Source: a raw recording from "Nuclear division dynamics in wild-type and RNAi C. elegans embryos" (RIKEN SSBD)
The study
A collection of 3D time-lapse DIC recordings of early C. elegans embryos, either wild type (N2) or with one gene silenced by RNAi, made to measure nuclear division dynamics. The record also lists another cpf-2 RNAi embryo and four wild-type embryos.

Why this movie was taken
It is one recording of many, not chosen for what it shows, and may be uneventful. It films one embryo after RNAi of cpf-2 (F56A8.6). There is no fluorescent marker: contrast is label-free DIC, in which nuclei usually look like smooth areas among granular cytoplasm. The six panels are six focal planes of the same embryo, 3.5 µm apart, in reading order (three above, three below), so a nucleus can pass from one panel to the next; they are not six embryos. The stated scale is 0.158 µm per pixel. There are 178 frames, 40 s apart, from 0 to 118.0 min. Time since fertilisation is not recorded and anterior is not marked. Each frame was shrunk and divided by its median brightness, so overall brightness changes cannot be interpreted. 22 frames are missing and appear black; these are gaps in the copy, not events. RNAi timing and strength are not given.

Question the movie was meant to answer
When and where do nuclei divide in an early embryo with cpf-2 silenced, and does this differ from wild type?

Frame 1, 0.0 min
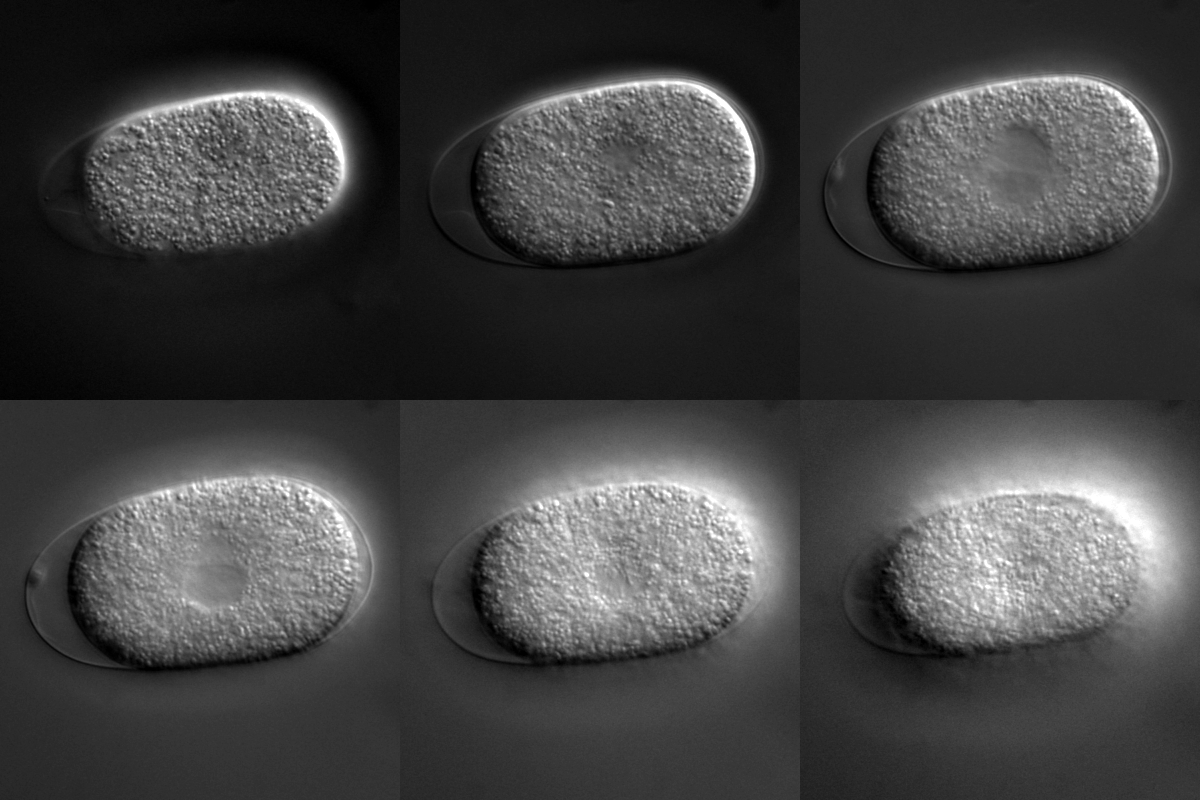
This is a one-cell C. elegans embryo, with yolk-granule-rich cytoplasm inside a clear eggshell, and it appears close to its first mitosis. Two smooth areas that exclude granules lie against each other near mid-length, one in the third plane and the other extending into the fourth. They are most likely the egg and sperm pronuclei, already met and centred. They sit side by side across the short axis, which suggests that the centrosome pair has rotated onto the long axis, although the centrosomes are not clearly resolved. No furrow is present. A small body in the wide gap at one end is probably a polar body, making that end the likely anterior.

In wild type, the pronuclear envelopes then break down and cortical pulling displaces the spindle posteriorly. The zygote cleaves into a larger anterior AB and a smaller P1, and AB divides a few minutes before P1.

cpf-2 encodes the worm relative of CstF-64, which helps cleave and polyadenylate mRNA 3′ ends. Early divisions run largely on maternal products, so silencing could act through faulty mRNA made in the germline or, later, in the embryo. The experiment asks whether division timing or position changes; so far, the zygote looks normal.

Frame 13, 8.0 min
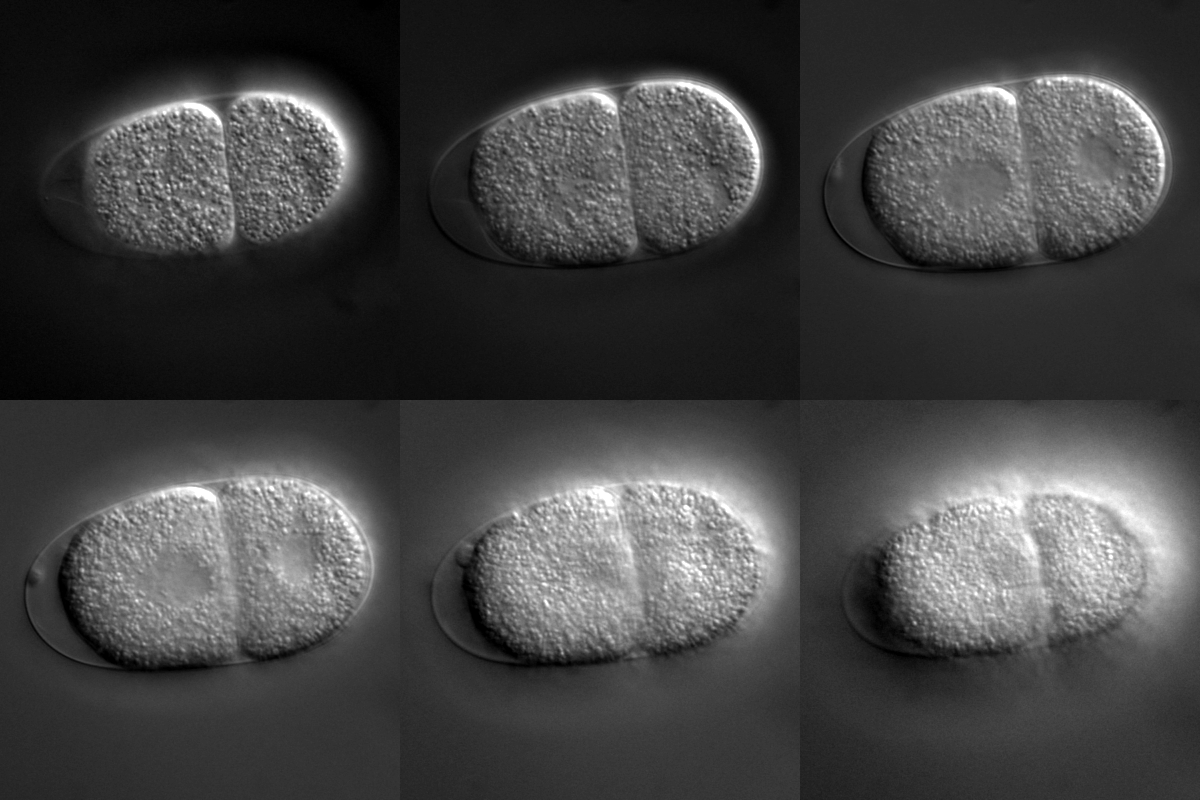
The zygote has completed its first mitosis and cytokinesis, so two cells now fill the space the zygote occupied. By 1.3 min the pronuclear outlines had faded, consistent with envelope breakdown. At 2.7 min granules were cleared from a long-axis zone reaching toward the presumed posterior, the expected spindle orientation. An indentation on one flank at 4.0 min marked early furrowing, probably driven by an actomyosin ring. By 6.7 min a complete boundary separated the daughters.

The cell at the polar-body end is modestly larger, about 54% of embryo length, which supports that end as anterior and makes the cells AB and P1. This is the asymmetry expected when cortical pulling displaces the spindle posteriorly. Each daughter now holds a smooth nuclear region, larger in AB, as nuclei re-form and grow.

The order and speed look broadly wild-type, so any cpf-2 depletion has not visibly blocked this division, perhaps because maternal products suffice.

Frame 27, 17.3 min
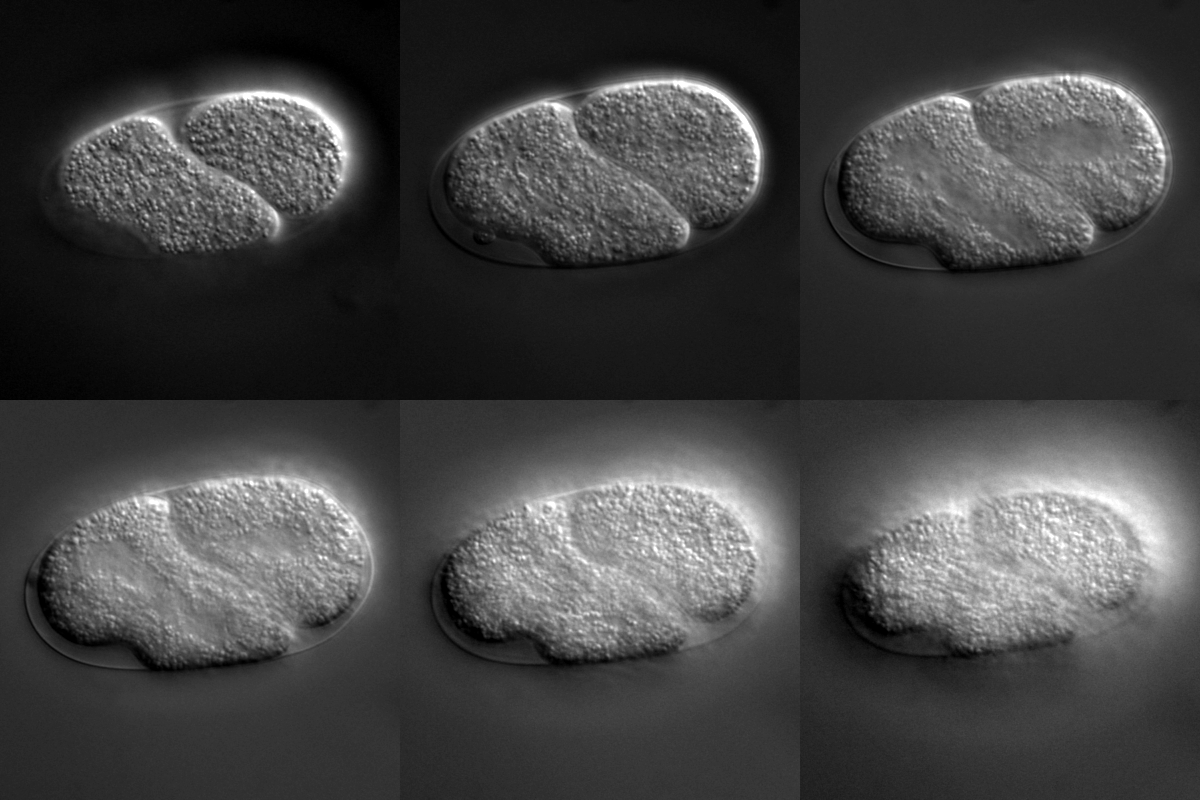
AB is in late mitosis and beginning to cleave, while P1 follows slightly behind. Both nuclei enlarged and rounded up until about 12.7 min. By 16.0 min the AB nucleus had lost its sharp outline, consistent with envelope breakdown, but P1's was still distinct, so the AB-before-P1 order is preserved.

P1's nucleus also moved from near the posterior cortex toward the cell centre, as expected when its centrosome-nucleus complex centres and rotates. Its cleared zone now stretches along the long axis, suggesting P1 too has entered mitosis with an anterior-posterior spindle.

Between 16.0 and 17.3 min AB elongated obliquely, filling the anterior gap and sliding one end past P1. Two smooth regions and a flank indentation suggest separating chromosomes and an incomplete furrow. In wild type, anaphase elongation within the eggshell skews AB this way; the posterior daughter, ABp, marks dorsal, so the indented flank is probably dorsal. No cpf-2 defect is apparent.

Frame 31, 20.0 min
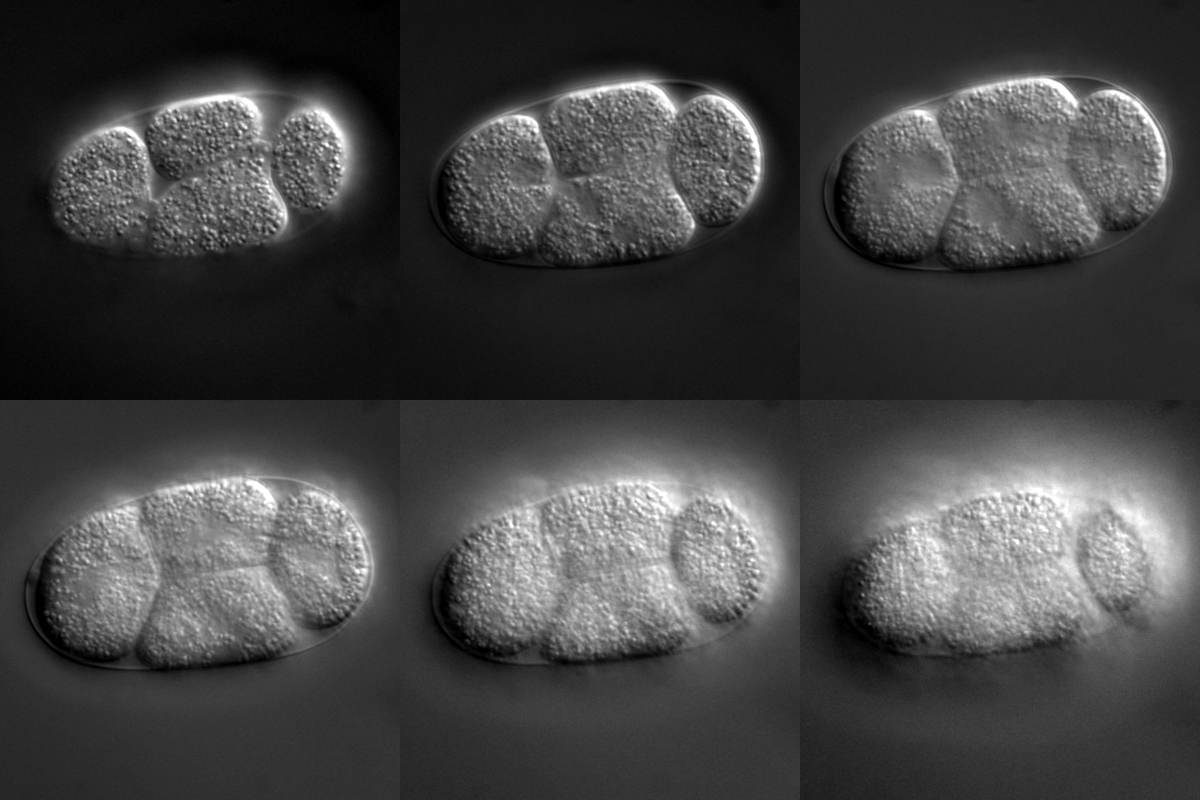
The embryo has reached the four-cell stage by completing two cleavages in sequence. AB's furrow deepened by 18.0 min and had separated ABa from ABp by 18.7 min. P1 then lengthened along the anterior-posterior axis, furrowed by 19.3 min, and by 20.0 min had become EMS and a smaller posterior P2. P1's furrow appeared about 2 min after AB's, a modest lag like that in wild type. There, unequal inheritance of cell-cycle regulators and stronger checkpoint activity slow P1.

The cells now form the normal diamond, with ABp opposite EMS, supporting the earlier dorsal assignment. Smooth areas in the AB daughters and P2 suggest nuclei re-forming. ABp and EMS border P2, whereas ABa does not. In wild type, P2 uses these contacts to send a Notch signal to ABp and a Wnt signal to EMS, though signalling cannot be seen here.

Division order, axis and P1's size asymmetry thus survive cpf-2 RNAi so far; subtler timing changes would need comparison with controls.

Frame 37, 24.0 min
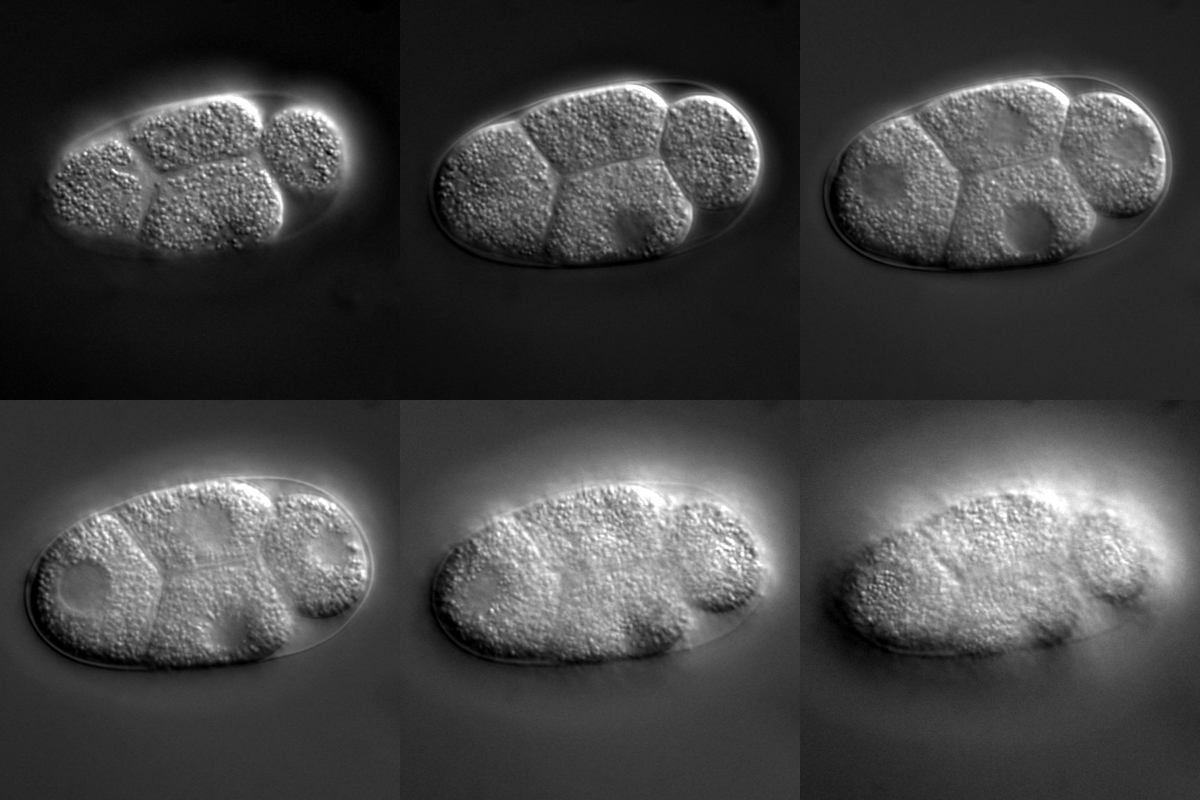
All four cells are now in interphase, rebuilding their nuclei and settling against one another. ABa and ABp lead: their nuclei were distinct by about 21.3-22.0 min and are now large and sharply outlined, while the EMS and P2 nuclei are fainter. This fits the earlier AB cleavage, so the lineage lag survives cytokinesis. The growth probably reflects import through rebuilt envelopes as chromatin decondenses and replicates, though neither process is visible.

ABp's nucleus also moved to the posterior part of its cell, near the outer cortex. Microtubules linking its centrosomes to the cortex may be shifting it, although cell reshaping could contribute.

The contacts straightened as EMS spread anteriorly along ABa, and P2 rounded up and shifted toward the EMS (ventral) side, opening a gap at the dorsal-posterior end. Adhesion and cortical tension within the eggshell probably drive this. P2 still touches ABp and EMS, so contact-dependent signalling remains possible. No cpf-2 defect is apparent.

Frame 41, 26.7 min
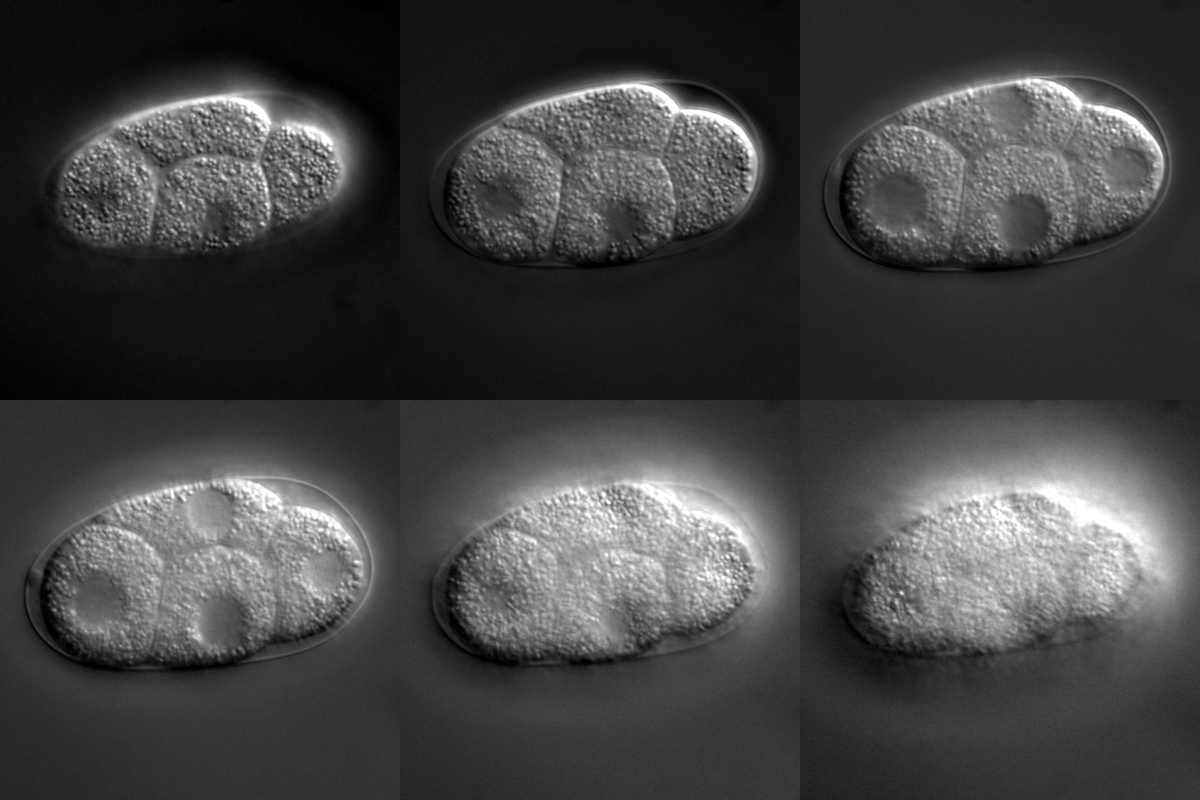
All four cells remain in interphase, with nuclei still growing while P2 changes position against its neighbours. ABa's nucleus has enlarged. The EMS and P2 nuclei, faint at 24.0 min, now have clear outlines, as expected if they are catching up after their later birth. No envelope has visibly broken down and no furrow has formed.

P2 reversed its ventral shift, moving dorsally between 24.0 and 26.7 min and closing the dorsal-posterior gap. Space has opened instead between EMS and P2 on the ventral side. P2 now abuts ABp broadly, preserving the interface needed for Notch signalling, while retaining contact with EMS.

ABa and ABp have become rounder, bulging against EMS, which extends farther anteriorly along ABa. Rising cortical tension before mitosis could contribute to the rounding, and changing adhesion and tension probably let P2 slide inside the eggshell. Mitosis itself has not begun visibly, and nothing yet points to a cpf-2 defect.

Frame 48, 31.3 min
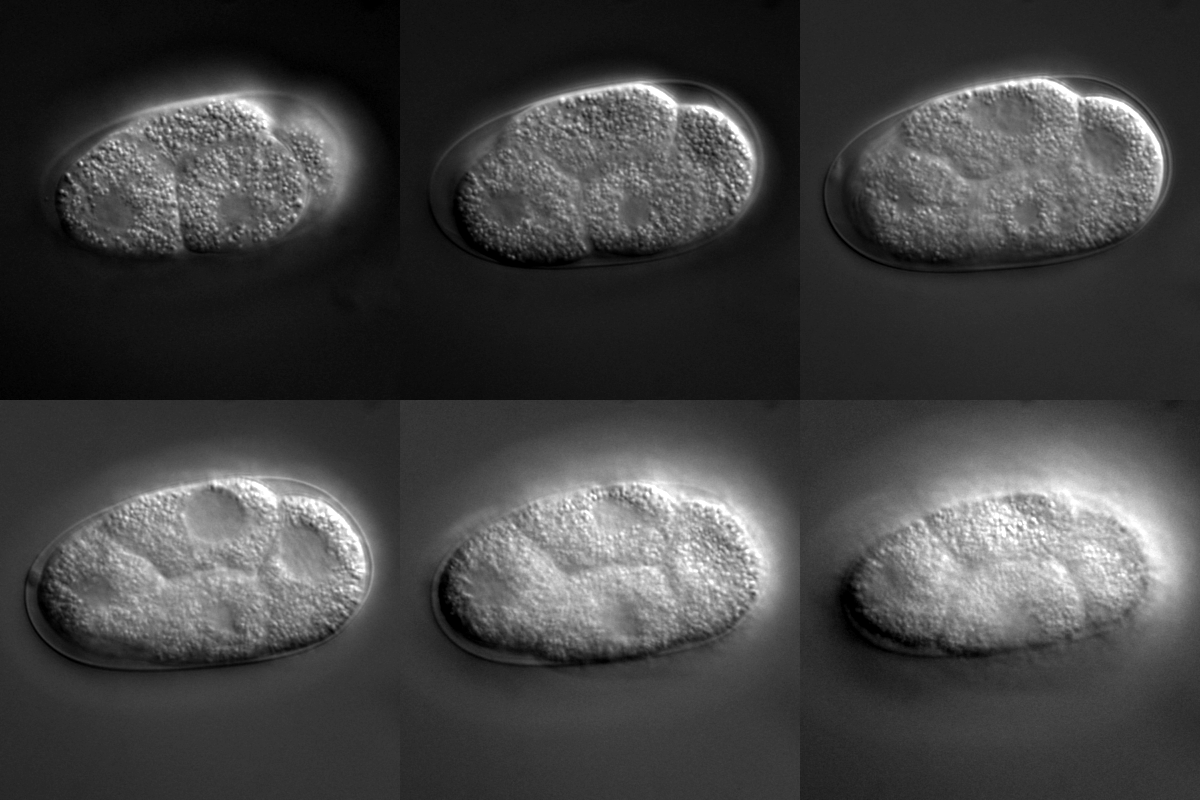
ABa and ABp have passed through mitosis almost together, while EMS and P2 remain in interphase. Their nuclei lost sharp edges between about 28.0 and 29.3 min, consistent with envelope breakdown, then shrank to small irregular clearings by 30.0 min. At 31.3 min each cell shows separate clear areas in shallow and deep planes, and the ABa-ABp boundary dissolves at mid-depth. This fits late anaphase or telophase, with both spindles along the optical axis and furrows seen nearly face-on; completed cytokinesis cannot be confirmed.

That axis is left-right, as in wild type, where chiral cortical flows skew these two divisions by about 20° and so break left-right symmetry (PMC7394549). ABa's deeper clear area lies slightly more anterior, perhaps the start of this skew.

The EMS nucleus has grown and keeps a clear outline; P2's has enlarged and moved ventrally toward EMS, probably carried by its centrosomes, while ABp spread posteriorly beside the cell. The lineage lag therefore persists, with no obvious cpf-2 defect.

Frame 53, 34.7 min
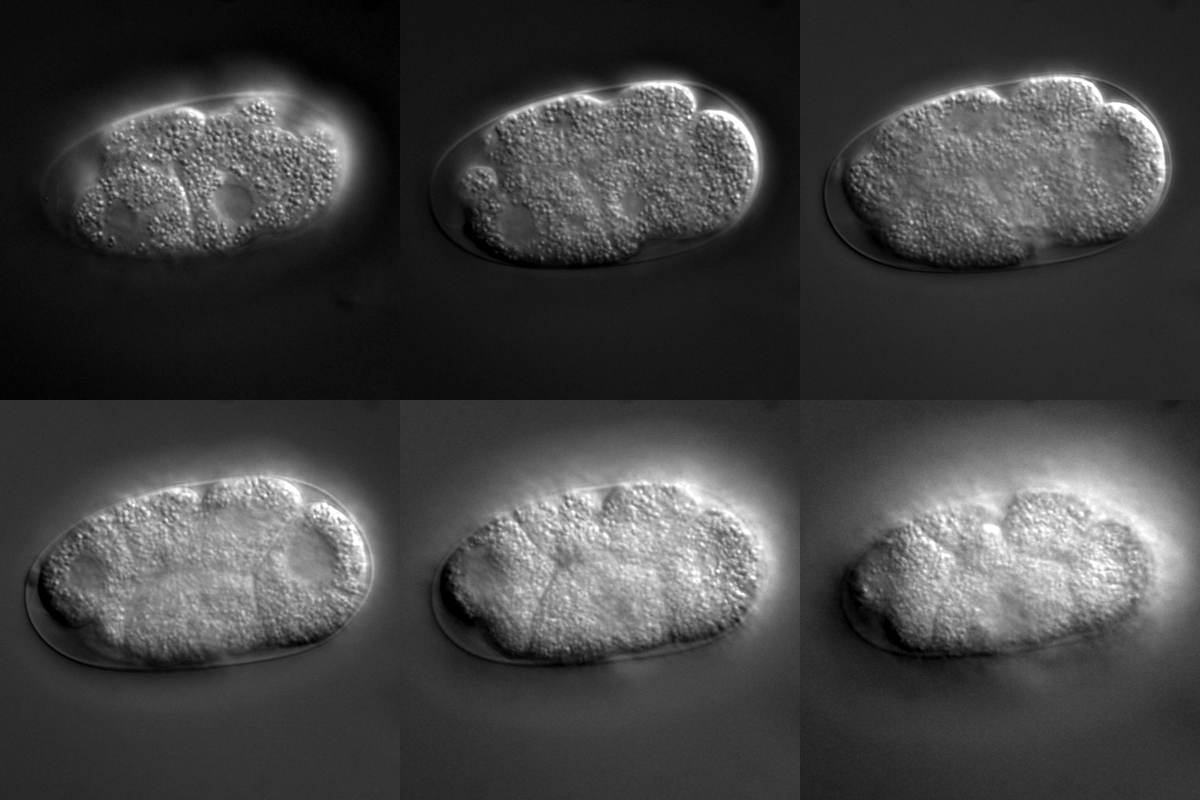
EMS is now dividing along the anterior-posterior axis, while the AB daughters rebuild their nuclei and P2 waits. The EMS nucleus lost its sharp edge between 31.3 and about 32.7 min, roughly 3 min after ABa and ABp. Its clearing then spread lengthwise as the cell elongated, and by 34.7 min a ventral furrow, visible in several planes, is starting to separate the prospective MS from E. In wild type, Wnt and Src-dependent signalling from P2 helps set this axis and makes the posterior daughter gut-fated. The orientation is consistent with that signalling having worked, but fate cannot be seen.

In the shallow AB daughters, round, outlined nuclei have re-formed. The deep ABa daughter now lies clearly anterior to its shallow sister, strengthening the earlier suggestion of chiral skew. Small granular lobes beside the shallow anterior cell and posterior EMS may be transient blebs from cortical contraction or parts of cells crossing the plane.

P2 keeps a distinct nucleus, preserving the AB-EMS-P2 order; no defect is evident.

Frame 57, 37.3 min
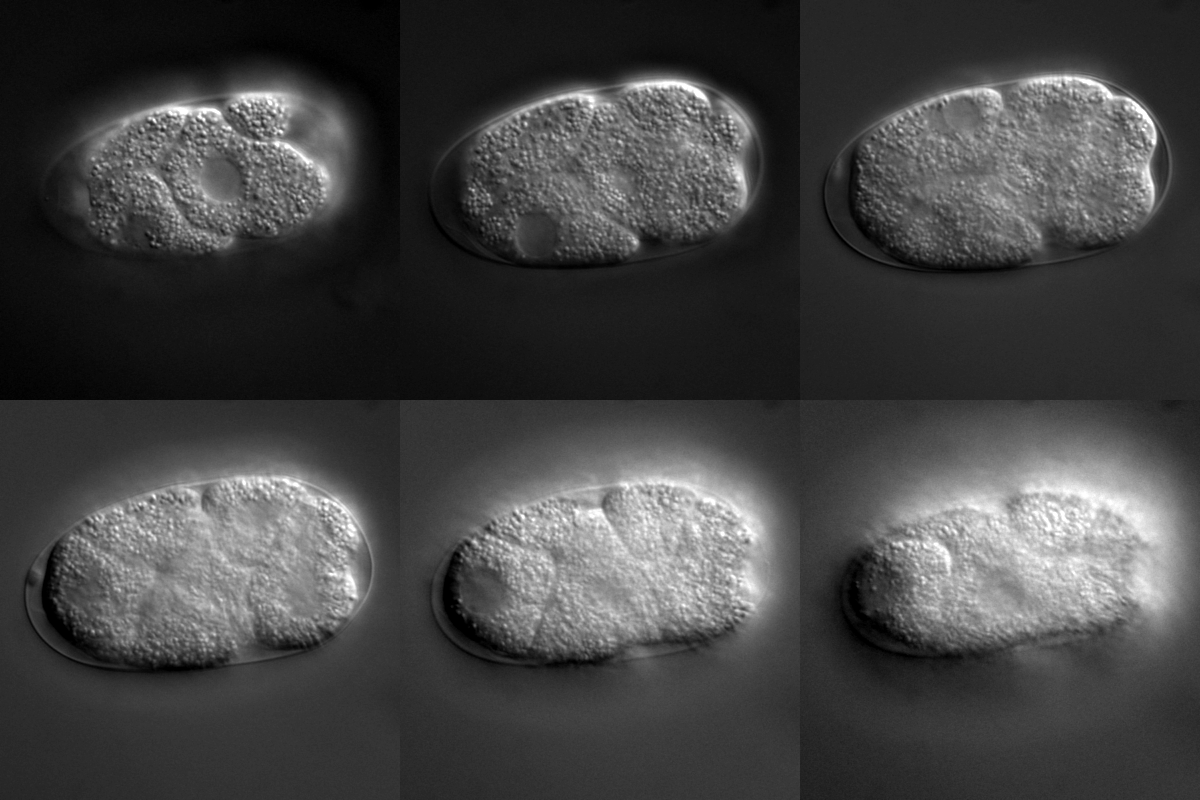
P2 has entered mitosis and is beginning to cleave, the last of the four cells to do so, while EMS completes its own division. P2's nuclear clearing lost definition between about 35 and 36 min and then spread dorsoventrally. By 37.3 min the posterior surface is indented in several planes, an early furrow between a dorsal and a ventral daughter, the prospective C and P3. In wild type, P3 inherits the germline determinants, though none are visible here.

EMS's ventral furrow now cuts inward through shallow and deep planes, separating MS in front from E behind, and a nucleus is re-forming in MS. The lobe at the shallow ventral-posterior side is part of E, since it joins that cell one plane deeper; the anterior lobe has flattened, as a bleb might.

The AB daughters are rebuilding larger, sharper nuclei. The shallow ABp daughter has broadened toward the anterior, while its anterior-dorsal neighbour, the shallow ABa daughter, tapers posteriorly, probably through changing adhesion and cortical tension. The AB-EMS-P2 mitotic order looks wild-type.

